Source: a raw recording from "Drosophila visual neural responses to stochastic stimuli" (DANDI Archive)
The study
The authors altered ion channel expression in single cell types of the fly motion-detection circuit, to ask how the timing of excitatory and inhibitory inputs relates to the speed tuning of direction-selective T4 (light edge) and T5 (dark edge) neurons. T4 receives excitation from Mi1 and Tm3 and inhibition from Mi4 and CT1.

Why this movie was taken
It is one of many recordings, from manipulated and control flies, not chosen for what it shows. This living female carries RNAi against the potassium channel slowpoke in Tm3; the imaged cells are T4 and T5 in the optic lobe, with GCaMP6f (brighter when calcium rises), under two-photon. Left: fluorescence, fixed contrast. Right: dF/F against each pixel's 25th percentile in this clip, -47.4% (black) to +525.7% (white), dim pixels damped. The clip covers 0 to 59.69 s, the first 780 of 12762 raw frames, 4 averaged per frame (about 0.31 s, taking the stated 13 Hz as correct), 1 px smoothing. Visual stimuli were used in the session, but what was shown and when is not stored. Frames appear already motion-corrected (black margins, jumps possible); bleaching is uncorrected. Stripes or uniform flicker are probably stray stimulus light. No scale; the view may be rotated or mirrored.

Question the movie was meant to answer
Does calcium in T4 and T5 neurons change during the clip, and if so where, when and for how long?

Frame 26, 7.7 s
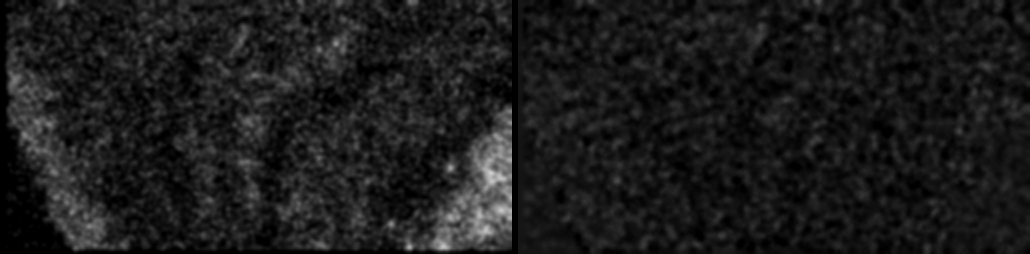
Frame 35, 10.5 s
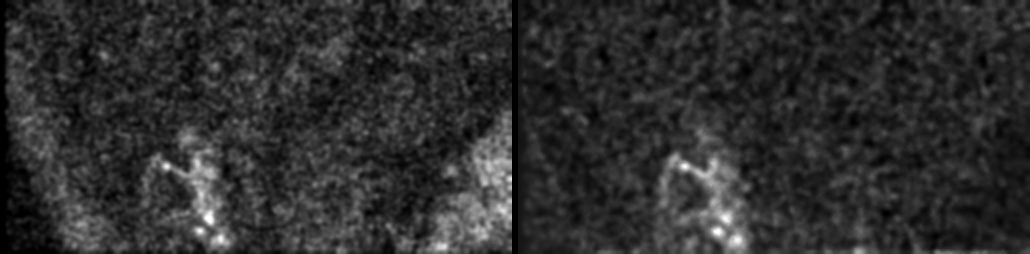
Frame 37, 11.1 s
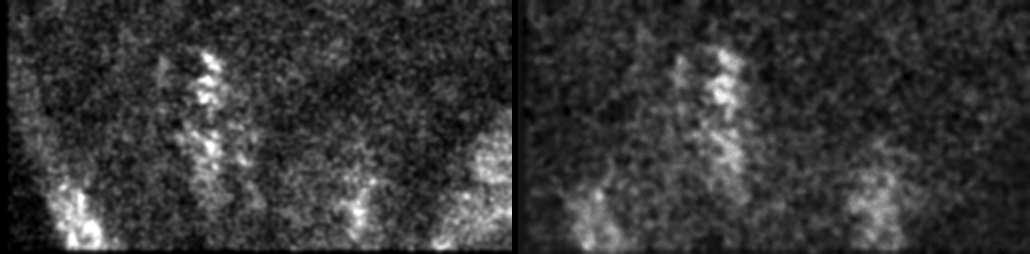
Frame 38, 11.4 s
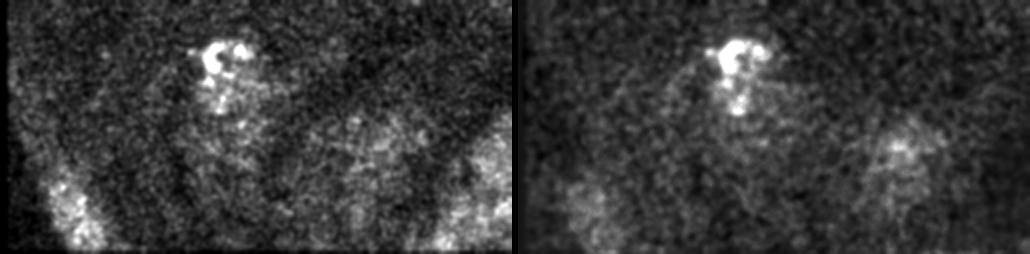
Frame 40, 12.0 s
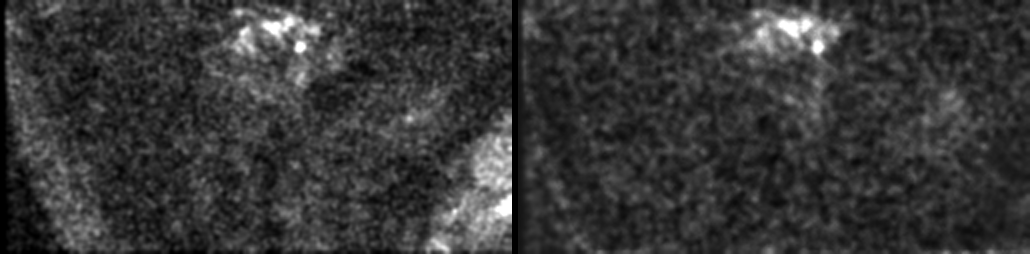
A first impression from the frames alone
Probable T4 dendrites respond at light onset, 2 to 3 s before terminals and at a different stretch from the later wave response. Frames: the band rises about 30 to 40% near 8, 32 and 56 s, as stray light starts to climb, while terminals stay quiet. In the 32.3 and 56.0 s frames the rise is clearest along the middle and upper band. The strong response 2 to 3 s later is at the opposite, lower end. The early rise recurs before wave 3, which runs the opposite way, so an edge passing those receptive fields in sequence does not explain it well. Inference: T4 dendrites may carry a direction-independent ON-onset calcium signal, from edge appearance or scattered light, that fails to reach terminals. Tm3 slowpoke knockdown could enlarge an ON transient, but this clip cannot show that. No matching rise precedes waves 2 and 4.

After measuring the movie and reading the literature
Early light-onset signal along probable T4 dendrites
In one fly, at 3 of 3 moments when the screen began to brighten, a strip of probable motion-sensing dendrites brightened for one to two seconds, about three seconds before the main wave, while the terminals that matched it in timing changed proportionally much less.

T4 cells receive light-onset excitation on dendrites in the innermost medulla layer and send axons to the lobula plate. In this fly a strip at the left, probably those dendrites, brightens when stray screen light begins to rise, about three seconds before the large travelling response.

Several decisive tests cannot be run: the stimulus is not stored, no opened control fly shows a usable strip, and the source paper could not be read. Repetition went mostly against the finding. Of five other movies one has a comparable strip; it shows no early rise in cycle 1 and only a later local rise in cycle 4.

The rise itself is seen at 3 of 3 light rises and 0 of 2 light falls. The middle and upper strip peaks at +51, +49 and +65%, with resting noise of 4.4%, and no other window approaches it. It survives three background references, although the clipped off-tissue corner under-corrects and the in-tissue reference reduces it by about 5 units. It is not confined to the strip: nearby tissue, the upper axon tract and a dark upper-right area also gain. Motion is small apart from a sub-pixel shift in cycle 4.

Could processing have produced it? Averaging four frames and 1 px smoothing lower and spread a signal but cannot create a regional rise locked to three onsets. The dF/F panel was not used. The single plane can hide terminals, and the excerpt holds only 3 rises out of 12762 raw frames.

The first reader placed it in the middle and upper strip; the lower strip rises too, by 21-34%. The claim that it fails to reach terminals is partly supported. For the lower strip, terminals that match it in timing are in view. There the early signal is 0.13-0.19 of the wave in the strip and about 0.035 in the terminals, in 3 of 3 cycles. That fits reduced transfer, but the strip mixes all T4 subtypes and the terminals include T5, so different cells could give the same numbers. For the middle and upper strip the matching terminals probably lie outside the image.

Wide-field light onset fits best, because the strip rises nearly together and similarly before waves that run in opposite directions. An edge entering the screen remains possible. Cell identity and mechanism are inferred, and no role for Tm3 slowpoke can be claimed.

The nearest paper opened is PMC13211874: T4 terminals hardly respond to full-field flashes in controls but do when C2 or C3 is blocked. What is left as new is a dendrite-side onset signal beside weak terminals, in one fly. I found no such comparison in print, in a limited search.

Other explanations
1. Edge entry or an edge crossing these columns together (about 25%). For: stimulus unknown; middle band barely joins the later wave; an edge perpendicular to the strip would light it at once. Against: similar early timing before opposite waves; the lower band responds both early and in the wave.
2. Different cells rather than reduced transfer. The band holds dendrites of all T4 subtypes, each terminal region only some subtypes plus T5, and the wave may favour one direction. This could produce the ratio difference without any dendrite-to-terminal loss. Not excluded.
3. Other labelled processes in or near M10 (about 10%). Driver could not be checked. Against: the same band carries a light-onset wave.
4. Stray light, focus or motion (about 5%). Against: the band exceeds tissue and row-matched references in 3 of 3; stray-light plateau is nearly uniform, about 73-79 units. For: diffuse early rise elsewhere and a sub-pixel band shift in cycle 4.
5. Tm3 slowpoke effect: cannot tell.

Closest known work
Nearest: PMC13211874 (opened in part). GCaMP6f in T4/T5 axon terminals; controls 'hardly responded' to full-field flashes, and blocking C2 and/or C3 made T4 respond strongly to light onset. Same: T4 receives light-onset drive without motion that stays small at terminals in normal flies. Differs: terminals only, known flashes, other manipulation, many flies. Left as possibly new: a dendrite-side onset signal beside weak terminals, in one fly.
PMC5582866 (opened in part): preferred-direction enhancement and null-direction suppression; the passages found do not treat dendrite onset.
PMC7069908 (opened in part): review placing direction selectivity on T4/T5 dendrites; no compartment comparison in the passages found.
PMC9474608 (source): could not be opened.

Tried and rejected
Stray light: tested with corner, in-tissue and row-matched references; the band rise survives all, smaller. Drift: registration small, except sub-pixel in cycle 4. Random timing: all other 3-frame windows scanned. Light-fall response: none comparable, 0 of 2. Ordered sweep along the band: none consistent. Repeated frames and band clipping: none. My own earlier claim that the topmost terminals clearly respond: withdrawn, only marginal above diffuse light. Control comparison in 190 and 294: no usable band.

